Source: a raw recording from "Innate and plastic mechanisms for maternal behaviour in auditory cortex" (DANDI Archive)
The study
Mouse pups away from the nest emit ultrasonic distress calls, and virgin females can learn to retrieve them while co-housed with a mother and litter. The authors imaged calcium in excitatory or inhibitory neurons of the auditory cortex of female mice while playing tones, recorded pup calls and calls morphed to be faster or slower.

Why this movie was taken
It is one of many recordings collected to compare responses to calls before and after co-housing; it was not chosen for what it shows and may be uneventful. NV106 (C57BL/6) was a pup-naive virgin at baseline. Prototypical calls (the most common interval between syllables) were played, but sound times are not stored. One grey panel shows in vivo two-photon imaging of a calcium indicator (type not recorded) in inhibitory neurons; a cell brightens as calcium rises with firing. The clip covers 0 to 59.14 s in 232 frames, about 0.26 s apart, an excerpt (raw frames 322-555 of 1220). A 3-frame (0.8 s) running mean and slight smoothing blur brief events; contrast is fixed; motion and bleaching are uncorrected. Scale is not recorded; the picture may be rotated or mirrored.

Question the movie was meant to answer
Do inhibitory neurons in a pup-naive female's auditory cortex change in brightness while prototypical pup calls are played, and which ones?

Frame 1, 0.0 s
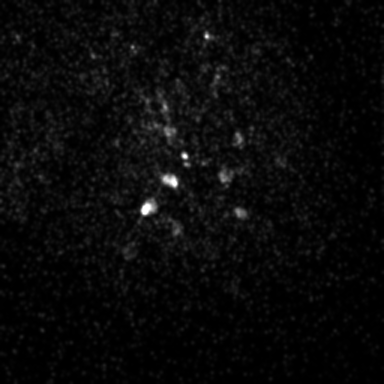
The inhibitory neurons of this virgin's auditory cortex sit sparsely in the tissue, as expected of a minority class; only about eight cell bodies carry enough indicator to stand out. In other cortical work, such interneurons receive thalamic and local excitatory input when a sound arrives, fire, and release GABA onto pyramidal cells and each other, limiting the size and timing of the cortical response. Spikes open voltage-gated calcium channels, and the indicator reports that calcium, rising quickly and decaying over about a second. The experiment asks whether prototypical pup calls drive these cells before the female has any pup experience.

At the start, two neighbouring somata are far brighter than the rest, and the brighter one gives off a thin neurite away from its neighbour. They may be firing, but high indicator expression, chronically raised calcium or an unhealthy, filled cell would look the same in one frame. Several dimmer cells, some with dark centres suggesting indicator kept out of the nucleus, probably hold calcium near rest. A compact bright spot with a fainter partner is too small for a typical soma here, and could be a dendrite cut in cross-section or a cell's edge. This frame is the reference for later changes.

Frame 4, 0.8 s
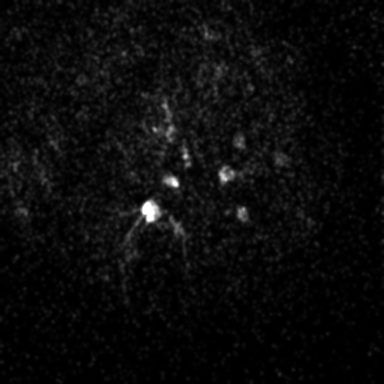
Calcium probably rises across the labelled tissue while the cortex also shifts in depth. The neuropil, the mesh of fine dendrites and axons between the somata, brightens by about 15%, and the cell with a dark centre brightens by about three quarters into a clear ring. A change of depth would be expected to exchange one set of fine processes for another, so it does not readily explain a gain spread through the tissue; shared synaptic drive does.

Movement is clear as well. The brightest neuron has a fuller soma and at least two or three neurites radiating from it, while its neighbour shrinks and faint somata appear at the sides. Firing could brighten cells, but would not reshape so many structures in opposite directions within 0.8 s. In awake mice, axial shifts of several micrometres can occur [PMC7318612].

The brightest neuron may also be firing, since calcium entering with back-propagating spikes would light its dendrites. A better-centred section could contribute to its gain and to the ring's, and one rise cannot be tied to a call.

The compact spot draws out into a beaded line, favouring a neurite over a cell edge. The dim patch beside the brightest neuron, which looked like a soma, now resolves as a branching process.

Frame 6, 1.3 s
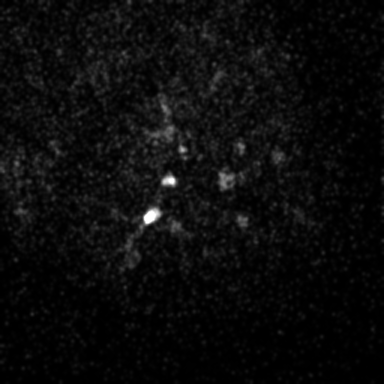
The neuropil keeps brightening, to roughly a quarter above its level at the start, so shared activity in the labelled network is probably still building or only just past. The larger somata do not follow it. The brightest neuron loses about a quarter of its signal and the dark-centred cell about a sixth, most likely because the cortex has moved again in depth and shows other parts of them.

The brightest neuron goes from a rounded soma with several neurites to a compact oblong with one clear process leading away from its neighbour, and the beaded neurite shortens again to a spot with a faint partner. Most of this comes after 1.0 s, and a dim ring, probably another interneuron's soma, emerges beside that remaining process.

Falling calcium could dim the dendrites and the dark-centred cell, whose crisp ring becomes a fainter, patchy disc. It would not by itself reshape the brightest soma. The reversal weakens the earlier suggestion that back-propagating spikes lit the dendrites, though firing beneath the movement remains possible. The tissue-wide rise is the better sign of activity, but no single neuron's change can yet be assigned to pup calls.

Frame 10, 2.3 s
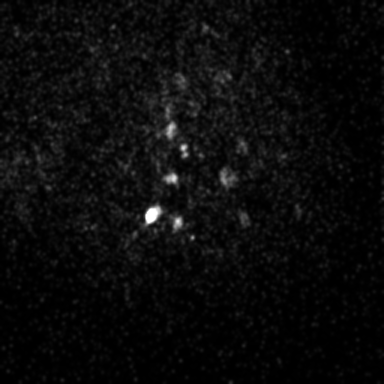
These inhibitory neurons are probably still being carried through the imaging plane as the cortex moves, now gradually over about a second. From 1.8 s the dark-centred cell loses its clear ring and becomes a patchy disc, as expected if the section slides from its nucleus into the cytoplasm above or below. Calcium entry would be more likely to brighten the ring than to erase the dark centre.

The brightest neuron's core stays near maximal while its process fades, its bright neighbour shrinks and dims, and the nearby ring-shaped soma disappears. Meanwhile, the branched process beyond that neighbour condenses into a short bright body, and the beaded neurite separates into two nearly equal spots, supporting dendrites cut across.

The patch beside the brightest neuron is the best candidate for a calcium rise, brightening steadily from 1.8 s. However, it also becomes more compact as a new spot appears nearby, so a better-centred neurite or small soma explains it equally well. A pup-call response remains unproven.

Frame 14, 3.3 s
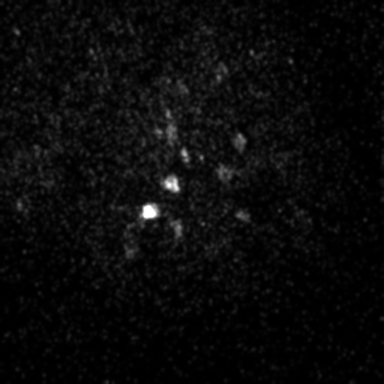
The cortex probably keeps sliding gradually through the imaging plane, bringing some inhibitory neurons into section while others leave it. The bright neuron's neighbour changes most: mainly after 2.6 s, its small cap opens through an arch into a full, uneven soma, as expected when the section moves from a cell's edge toward its middle. Calcium entry may add to this brightening, but would not by itself enlarge the soma's outline.

Another interneuron at the side emerges as a faint ring and then fills in, while the formerly dark-centred cell and the branched process fade. The two neurite spots join into a short rod by 2.8 s, strengthening the view that they belong to one dendrite.

The patch beside the brightest neuron dims and stretches after 2.8 s, and its companion spot disappears. Calcium decay could dim it, but the altered shape weakens its standing as a firing candidate. No pup-call response can be assigned.

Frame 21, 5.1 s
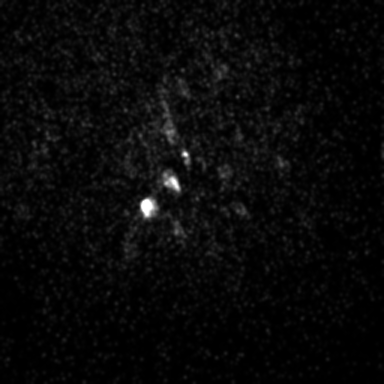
The inhibitory neurons mostly show new cross-sections as the cortex keeps drifting, with one or two possible calcium changes underneath. The bright neuron's neighbour brightens by 4.1 s, holds through 4.6 s, then splits into a bright wedge and a dimmer remainder. Calcium entering a soma should spread through its cytoplasm within this time, so the lasting split suggests an obliquely cut dendrite base or a second overlapping cell. The earlier rise could include firing, but the outline changed with it.

The interneuron that had filled in off to the side fades steadily from about 3.6 s and is nearly lost by 5.1 s. Calcium decay would fit that pace, as would the cell leaving the plane; another side cell meanwhile turns from a filled patch into a faint ring, which favours movement.

The rod-like neurite again becomes a bright spot with a faint partner from 4.6 s, probably a dendrite cut at a new depth. The branched process lengthens into a tapering body, perhaps a soma with its dendrite. No pup-call response can be assigned.

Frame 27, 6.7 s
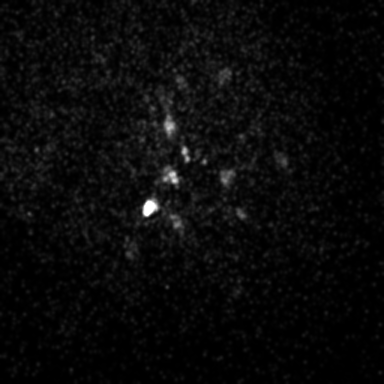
The cortex is still probably drifting through the imaging plane, and the changing sections now reveal more of these interneurons' anatomy. The tapering body beyond the bright neuron's neighbour rounds up by 5.6 s with thin dendrites leaving it, shows a dark centre around 6.1 s, then fills in. This supports a soma with dendrites and corrects my earlier reading of it as only a branched process.

The interneuron off to the side is the better calcium candidate: it brightens from 5.4 to about 6.1 s and stays raised. However, it passes from faint patch to ring to filled body, so movement toward its middle could explain the rise.

The neighbour's soma dims and breaks into several lumps, probably its edge or dendrite bases cut across, since cytoplasmic calcium should not stay so divided. The brightest neuron's core remains near maximal, favouring heavy indicator or chronically high calcium over brief firing, though further rises could be hidden. No call response can be assigned.

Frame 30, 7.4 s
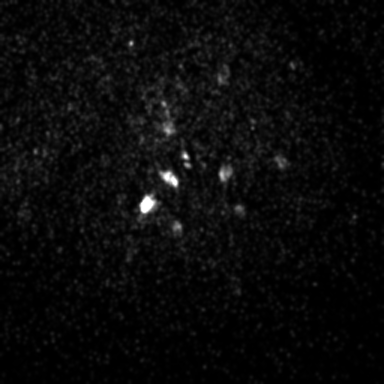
The bright neuron's neighbour now gives one of the stronger candidate calcium rises. Its separate lumps merge by 6.9 s into a continuous body, which brightens steadily and nears the brightest neuron's level by 7.4 s. Spike-driven calcium entry could do this in half a second, but the body also narrows from a broad patch to a compact oblong, so a new section through brighter cytoplasm is at least as likely.

Other interneurons support continued movement. Beyond the neighbour, the tapering soma dims while its dendrite sharpens at 6.9 s, then is left as beads farther out. Falling calcium alone would not make a dendrite easier to trace, and this strengthens its reading as a soma with a dendrite. The side interneuron changes from a filled wedge to a smaller body with a dark centre, probably its nucleus, and a faint process. Its raised brightness therefore remains ambiguous, and no pup-call response can be assigned.

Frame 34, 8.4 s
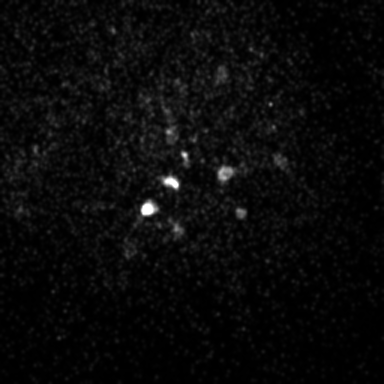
The cortex now seems to bring several inhibitory neurons closer to their mid-planes, a slower and more coherent change than before. The side interneuron's dark centre opens by 7.9 s into a C-shaped rim, which closes into a ring by 8.4 s as its faint process disappears. This strengthens the reading of that centre as a nucleus with little indicator. Its rim is somewhat brighter than at 7.4 s, but better centring could explain that without firing.

The bright neuron's neighbour fuses into a smooth crescent and stays bright. A call-evoked calcium rise could persist this long, but the continuing change in outline keeps it only a candidate.

The brightest neuron regains its thin process from 7.7 s, and the dim ring-like patch near the process's far end reappears, probably the soma seen around 1.3 s. That return favours the tissue revisiting a similar depth. The two neurite spots also rejoin into a tapering rod, again fitting one dendrite. No pup-call response can be assigned.

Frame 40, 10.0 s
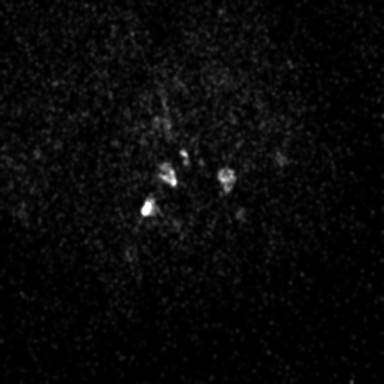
The side interneuron keeps gaining signal, by about a quarter through 9.7 s, while the neuropil slowly dims, so its rise is not part of a general brightening. Most of the inhibitory neurons hold their positions in the plane over that time, which makes calcium building in this cell plausible, although it fills in around 9.2 s and regains its ring by 9.5 s, as if its nucleus left and re-entered the section.

Then the cortex probably jolts to another depth. The bright neuron's neighbour stays compact and bright while narrowing from crescent to wedge, then abruptly opens into a larger, patchy soma with a dim interior, keeping a bright tip. Calcium decay could lower its brightness but would not enlarge its outline, so the crescent seen at 8.4 s was probably a cut near this cell's edge. By 10.0 s the side interneuron has a tapering extension, probably a dendrite base, although averaging across a jolt could superimpose two positions.

The smaller side soma and the patch beside the brightest neuron fade more gradually. Falling calcium fits, but so does drift out of plane, so no pup-call response can be assigned.

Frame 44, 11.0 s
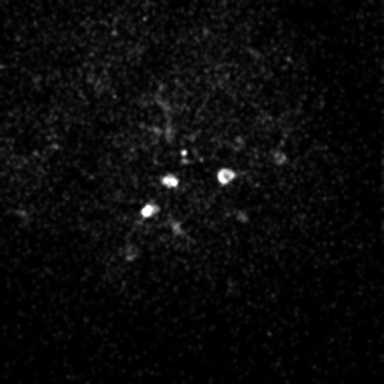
The neuropil brightens by about a quarter after 10.0 s, probably as shared drive reaches the labelled network, and the side interneuron rises steeply with it. A similar tissue-wide rise peaked near 1.3-1.5 s, about 10 s earlier, so a repeated stimulus becomes a possibility, though two events do not make a rhythm. The side cell had already been climbing since about 5.4 s and gains nearly half again in this one second.

It fills its cytoplasm by 10.5 s, then sharpens into a bright ring around a dark nucleus by 11.0 s, with a faint process leaving it. Calcium entry would light that rim and leave an indicator-poor nucleus dark.

Movement goes on at the same time. The neighbour shrinks from its large, patchy section to a compact, two-lobed body while brightening only briefly, to about 10.8 s. The brightest neuron's process and the dim soma near its far end return, while the rod again becomes a spot with a faint partner. The patch beside the brightest neuron emerges with radiating branches, reviving its reading as a branching process, perhaps with a small soma. A sound could also startle the mouse and shift the plane, so timing alone would not separate hearing from movement.

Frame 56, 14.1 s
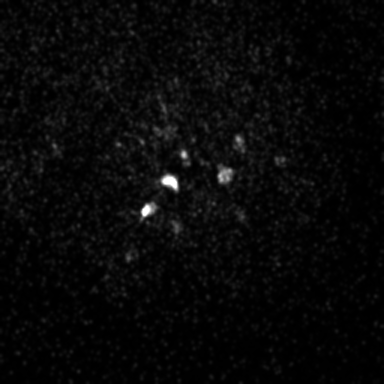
The network-wide rise subsides, and the side interneuron's fall is now easier to read as calcium being cleared. Neuropil brightness is halfway back by about 12 s. The side cell holds its peak until about 11.8 s and keeps its ring and nearly its outline while dimming modestly through 12.5 s. It fades most after 13.1 s, becoming a patchy disc without a clear nucleus by 14.1 s, so the later loss probably includes a section moved into cytoplasm above or below.

The neighbour goes the opposite way, which weakens the idea that it shared the 11.0 s rise. It fuses from two lobes into a smooth, brighter crescent, mainly after 13.1 s. Firing could add to that, but a similar crescent appeared around 8.4 s, so a returning section is probable.

A dim interneuron near the side cell gradually becomes a clear ring around 13.1 s, more than doubling its signal after the neuropil has begun to fall, then a lopsided body. That suits a soma crossing the plane, though late firing may contribute. The brightest neuron's total signal slips by about a fifth, hidden in part because its core remains at the display limit. No change can yet be assigned to a call.

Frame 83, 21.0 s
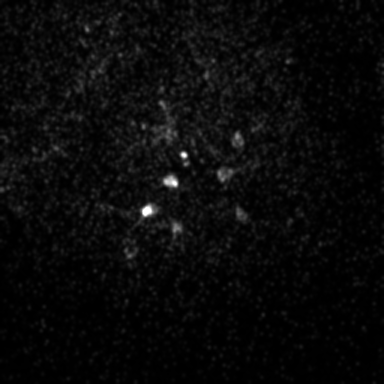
The neuropil brightens again after about 20 s, by nearly half at 21.0 s, so the labelled network is probably being driven a third time, about 10 s after the second. In recordings from two other pup-naive mice played the same calls, tissue-wide rises tend to begin at this same point of a roughly 10.2 s recording cycle, which makes call playback the likely trigger. The small interneuron beside the side cell more than doubles from 18.7 s, while the side interneuron itself gains only a little.

Before that, the side cell shows a slow fall, keeping a clear ring at 15.4 s and dimming through about 19 s while still roughly outlined. At 21.0 s the two-lobed neighbour, the brightest neuron's process, the ring-shaped soma near its far end and the branched patch look much as at 11.0 s, yet this cell is only a third as bright. Depth alone explains that poorly, though local tilt could contribute.

The brightest neuron dims by about a third to 16.1 s as its soma narrows, then nearly doubles by 18.4 s as its process and the ring-shaped soma come back into view, so depth probably governs that swing. The neighbour stays bright until about 18.7 s, then shrinks and dims. The rod repeatedly turns into two spots and back, and a second neurite appears beside it at 20.0 s, as expected of continuing movement.

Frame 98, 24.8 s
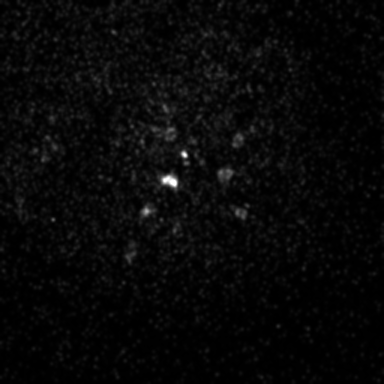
The third tissue-wide rise peaks at about 21.2 s and falls by half within roughly a second, as brief shared firing followed by calcium clearance would. The small interneuron beside the side cell peaks with it and loses more than half its signal by 22.8 s, making it a second candidate for a stimulus-linked response.

The brightest inhibitory neuron, already well below its early level, now falls to about a third of its 21.0 s signal. Its process is lost by about 22.3 s, its soma narrows to a wedge by 23.0 s, and then its core fades to a dim, lumpy remnant. A filled cell would look like this on leaving the plane. The end of sustained firing could also lower calcium over seconds, so the loss does not settle why it was bright.

Its neighbour instead brightens, mostly after 23.0 s, into two bright lobes. One cell silencing the other through GABA is conceivable, but the shape changes favour depth movement. The neurite pair stays nearly unchanged, as expected of a dendrite running steeply through the plane.

The side interneuron regains a clear ring from 21.5 to 24.1 s, brightest near 23.6 s after the neuropil has fallen, then becomes a fainter, filled disc. Its slow gain therefore fits a changing section or its own firing better than the brief shared rise.

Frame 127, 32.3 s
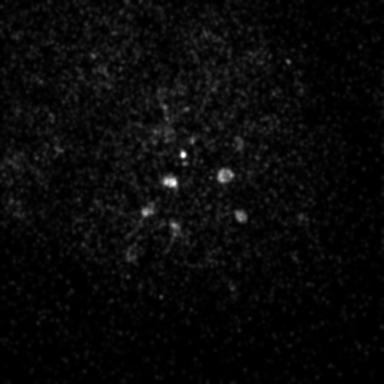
The network is probably driven again. The neuropil brightens by about half between 30.5 and 32.3 s, about 11 s after the last rise and so close to the roughly 10 s spacing. The side interneuron more than doubles over the same interval, from a diffuse disc to a much brighter ring of nearly the same size, and the smaller side soma nearly doubles. Shared excitation during a call explains this more simply than depth, since the gain extends through most of the tissue. It is not universal: the small interneuron beside the side cell, which rose at 21 s, stays flat. The rod becomes a spot in the same interval, so movement, perhaps set off by the sound, still contributes.

The brightest neuron stays dim even though much of its surrounding anatomy is back in section. By 32.3 s its faint process, the ring-shaped soma near that process's far end and the branched patch beside it have returned, much as at 11.0 and 21.0 s, when its core was near the display limit. Sliding out of plane therefore explains the loss less well. Sustained firing may have ended or the indicator may have bleached, though local tilt could still keep its core out of plane. The neighbour dims from about 25 s to 31 s and gains only slightly during the shared rise.

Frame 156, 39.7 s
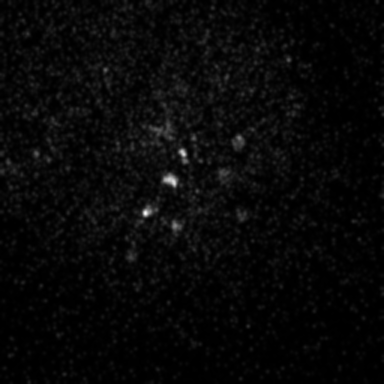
The side interneuron and the smaller side soma dim after the shared rise, as calcium would when firing stops. The neuropil is halfway back by about 33 s, and the side cell falls over the same second or so to roughly 60% of its 32.3 s signal. By 35.8 s the rod's spot and partner and the neighbour's two lobes look much as they did at 32.3 s, yet the side cell's rim is thinner and dimmer around a still-dark nucleus, and the smaller soma is almost lost. Local tilt could still take both cells off-plane, and by 39.7 s the side cell is a faint patch without a clear nucleus, so its later fading probably includes movement.

No comparable tissue-wide rise follows before 39.7 s, which fits a stimulus that comes only every ten seconds or so.

The brightest neuron regains a bright tip by 34.8 s, loses nearly half its signal by 35.8 s, then recovers from about 37 s. These swings come while the neuropil is low, so they are more likely changes of section or the cell's own activity than part of the shared response. The dim interneuron near the brightest neuron's process returns as a ring at 38.4 s, and the one beside the side cell also strengthens, without a matching rise elsewhere.

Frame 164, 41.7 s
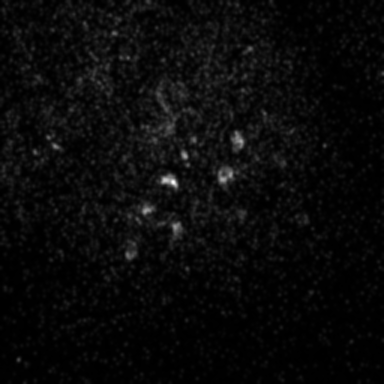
A tissue-wide rise returns about 10 s after the last, and two inhibitory neurons rise steeply with it. The neuropil brightens by more than half from 40.2 s to 41.7 s. The side interneuron goes from a dim patch to a bright ring around a dark nucleus, mostly between 41.0 and 41.5 s, and the small interneuron beside it doubles by 41.7 s. Spike-driven calcium entry fits that speed, and the breadth of the gain favours shared drive, probably the call, over a revisited depth.

The cortex is moving too. The bright neuron's neighbour swells from crescent to full soma by 40.7 s, then becomes a crescent again, and the neurite turns from spots to rod and back. Much of this precedes or overlaps the steep brightening, so a movement may accompany or even trigger part of it; in mouse visual cortex, sound-evoked activity was predicted by small body movements elicited by each sound [PMC9905016].

The ring-shaped soma near the brightest neuron's process and the branches by its patch return in the same step, and long thin processes emerge from the branched patch beyond the neurite, as dendrites lit by calcium or entering the plane would. The brightest neuron's bright tip is lost by about 40.5 s and recovers only slightly, so the response is selective among somata even though it is broad in the neuropil.

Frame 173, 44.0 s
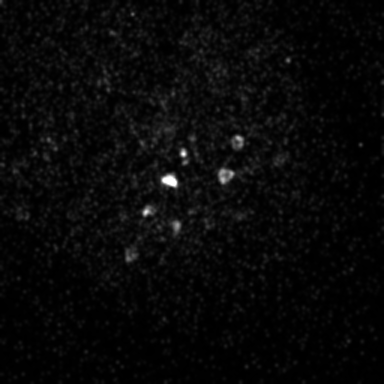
The shared rise peaks and decays while different interneurons follow different courses. Neuropil brightness is greatest at about 42.0 s and back near its earlier level by 44.0 s. The small interneuron beside the side cell peaks at 42.2 s and loses about a quarter by 43.5 s. The ring-shaped soma near the brightest neuron's process peaks at 42.8 s and then loses its outline. The side interneuron reaches its highest level of this interval at about 42.5 s, dips by a quarter and begins to recover, keeping its ring throughout. Rising and falling calcium explains this sequence better than one passage through the plane.

The neighbour acts late, climbing from about 42.5 s through two lobes into a solid wedge near the display maximum by 44.0 s. Repeated spiking could accumulate calcium at this pace, but it comes while the neuropil is falling, so it is not part of the fast shared response. A slower response, its own firing or a new section remain possible. The nearby neurite brightens by 43.0 s and might belong to this cell.

Movement still competes, since the small interneuron turns from a lumpy body into a ring and the long dendrites beyond the neurite fade by 43.0 s. The side cell's stable ring shows that it alone is a poor guide to depth.

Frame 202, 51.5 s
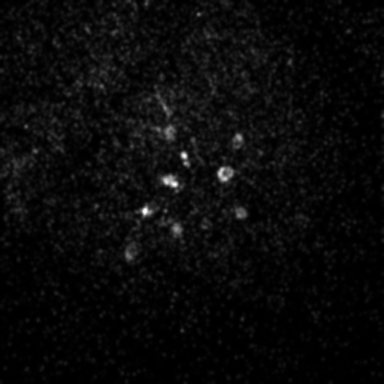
Several inhibitory neurons brighten together after 50.2 s as the neuropil again rises by about half, about 10 s after the previous rise, the strongest shared response of recent cycles. The side interneuron more than triples in about a second to a bright ring around its dark nucleus, the small interneuron beside it doubles, the brightest neuron regains a bright tip, and the soma beyond the neurite reappears with its straight dendrite. Shared excitation could load calcium into all of these.

Tissue-wide rises have now come near 1.5, 11, 21, 32, 42 and 51 s. That regularity, matched to the recording cycle in other naive mice hearing these calls, makes the calls their probable cause, though logged sound times would be needed to confirm it. A sound could also make the mouse move; the neurite's change from rod to two spots shows movement here.

The neighbour does not simply mirror the others. It peaks at 44.5 s, is still bright at 47.4 s, and loses about two fifths of its signal by 49.4 s, a second before the shared rise, then partly recovers. Its fall is calcium decay or a new section, and inhibition by the cells that brighten later cannot explain its start. Between responses, the side interneuron and the small one beside it each lose most of their 44 s signal.

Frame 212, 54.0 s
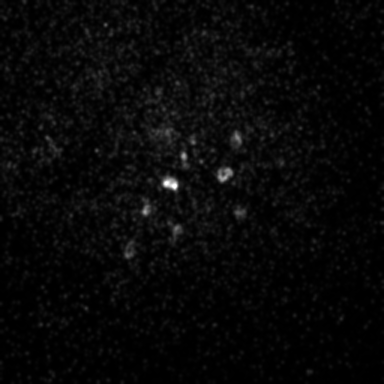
The shared response peaks just after 51.5 s and then decays, as calcium would after a burst of firing. The side interneuron peaks at about 52.0 s and the neuropil at 52.0-52.2 s, where it is about 60% above its level before the rise; the neuropil is nearly back by 54.0 s, while the side cell has lost about a third. The small interneuron beside it peaks slightly earlier, the smaller side soma slightly later at 52.5 s, and the brightest neuron's tip fades mainly after 52.2 s. A coherent rise and fall across cells and neuropil supports a network response at the expected call time.

Movement shapes the details. The soma beyond the neurite loses its straight dendrite by 53.3 s and then its outline, and the side interneuron's ring fills in around 52.0 s before reopening with a notch and a dimmer rim.

The bright neuron's neighbour is dimmest at 52.2 s, while the others are near their peaks, then brightens into a crescent by 53.3 s and two lobes. Inhibition during the burst followed by release is conceivable, but a returning section is simpler. Its crescent here accompanies a dim tip in the brightest neuron, so the two are not reliably paired. The neurite dims abruptly after 53.5 s while the neighbour stays bright, which weakens any link between them.

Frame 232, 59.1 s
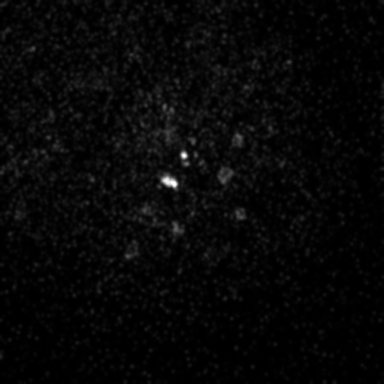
The labelled network is comparatively quiet to the end, with only a small neuropil rise around 55.6 s and nothing like the tissue-wide rises seen about every ten seconds. The side interneuron and the brightest neuron's tip lose signal gradually, mostly after about 55 s, as they might if earlier firing had ended and calcium was being cleared. By 59.1 s the side cell holds about half its 54.0 s signal.

From 55.8 s the bright neuron's neighbour stays bright and compact and the neurite remains a spot with a partner. The local depth is therefore probably steadier, and general bleaching is an unlikely explanation. The side cell nearly keeps its outline, but its nucleus becomes indistinct from 56.6 to 58.4 s, and a thin dendrite beyond the neurite comes and goes, so slight drift or tilt still competes.

The earlier step is more clearly movement: at 54.8 s the neighbour opens into a wider, dimmer, patchy soma as the neurite lengthens into a rod, and both revert by 55.8 s. The neighbour opened similarly near 10.0 and 40.7 s.

The side interneuron remains the best candidate for a call response because it brightened during every tissue-wide rise, weakly near 21 s. Without logged sound times or motion correction that remains a strong inference, not proof.

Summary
Cortical interneurons excited by sound fire and release GABA, which limits pyramidal-cell output. Spikes let calcium in, and the indicator brightens. About eight interneurons stood out in this virgin's auditory cortex. The neuropil between them, made of fine labelled processes, brightened across the tissue near 1.5, 11, 21, 32, 42 and 52 s, by a quarter to about 60%, rising over one to two seconds and mostly halving in about one to two.

The side interneuron gained signal in all six of these events, weakly near 21 s. The small interneuron beside it joined at 11, 21, 42 and 52 s, its 11 s rise outlasting the neuropil's. The side cell also changed between events, notably its climb from 5.4 to 9.7 s. The brightest neuron declined from its early level to about a third by 16 s, rebounded at 18.4 s, fell again by 24.8 s, partly recovered several times, and was almost lost at 59.1 s. Its neighbour stayed conspicuous while its outline kept changing. Cortex moving in depth reshaped many cells: somata opened into rings or shrank to caps, and a neurite alternated between rod and spots (0.8-10.0 s, 40.7 s, 54.8 s).

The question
Probably yes, for some cells. The rises recur about every 10.2 s. In recordings from two other naive mice played the same calls, tissue-wide rises begin at nearly the same point of the recording cycle, which strongly suggests a fixed playback schedule, although sound times are not stored. The side interneuron is the best responder and the small one beside it the second. The brightest neuron and its neighbour do not follow the schedule consistently. Depth alone explains this poorly: at 0.0, 11.0 and 59.1 s much of the nearby anatomy looks similar, yet the side cell is about three to four times brighter at 11.0 s, and somata are less sensitive than fine processes to shifts of a few micrometres [PMC7318612]. Uncorrected movement and sound-triggered body movement remain possible contributors; such movements predicted sound-evoked activity in visual cortex [PMC9905016]. Without comparison to recordings after co-housing, the movie says nothing about learning.

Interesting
1. The neuropil follows the schedule more faithfully than most somata. It may pool many weakly responding interneurons, or the processes of cells outside the plane. My confidence is high for the recurrence, fairly high for a link to playback, and low for direct hearing versus sound-triggered movement. Sound logs, silent trials and body or pupil video would separate these.

2. The brightest neuron is almost lost at 59.1 s, although nearby anatomy resembles that at 0.0 s. Sustained firing may have ended, or an overfilled, unhealthy cell may have bleached or tilted out of plane. I am fairly confident of the loss, not its cause. Volumetric imaging with a calcium-insensitive second fluorophore would test this, and re-imaging days later would check its health.

3. The neighbour is dimmest at 52.2 s while other interneurons peak, and it climbs after the 42 s event as the neuropil falls. Inhibition followed by release is possible, but much of its dimming before 52 s came by 49.4 s, ahead of the shared rise, and its section was changing, so confidence is low. Motion-corrected averages over many calls, then optogenetic activation of one cell, could test it.

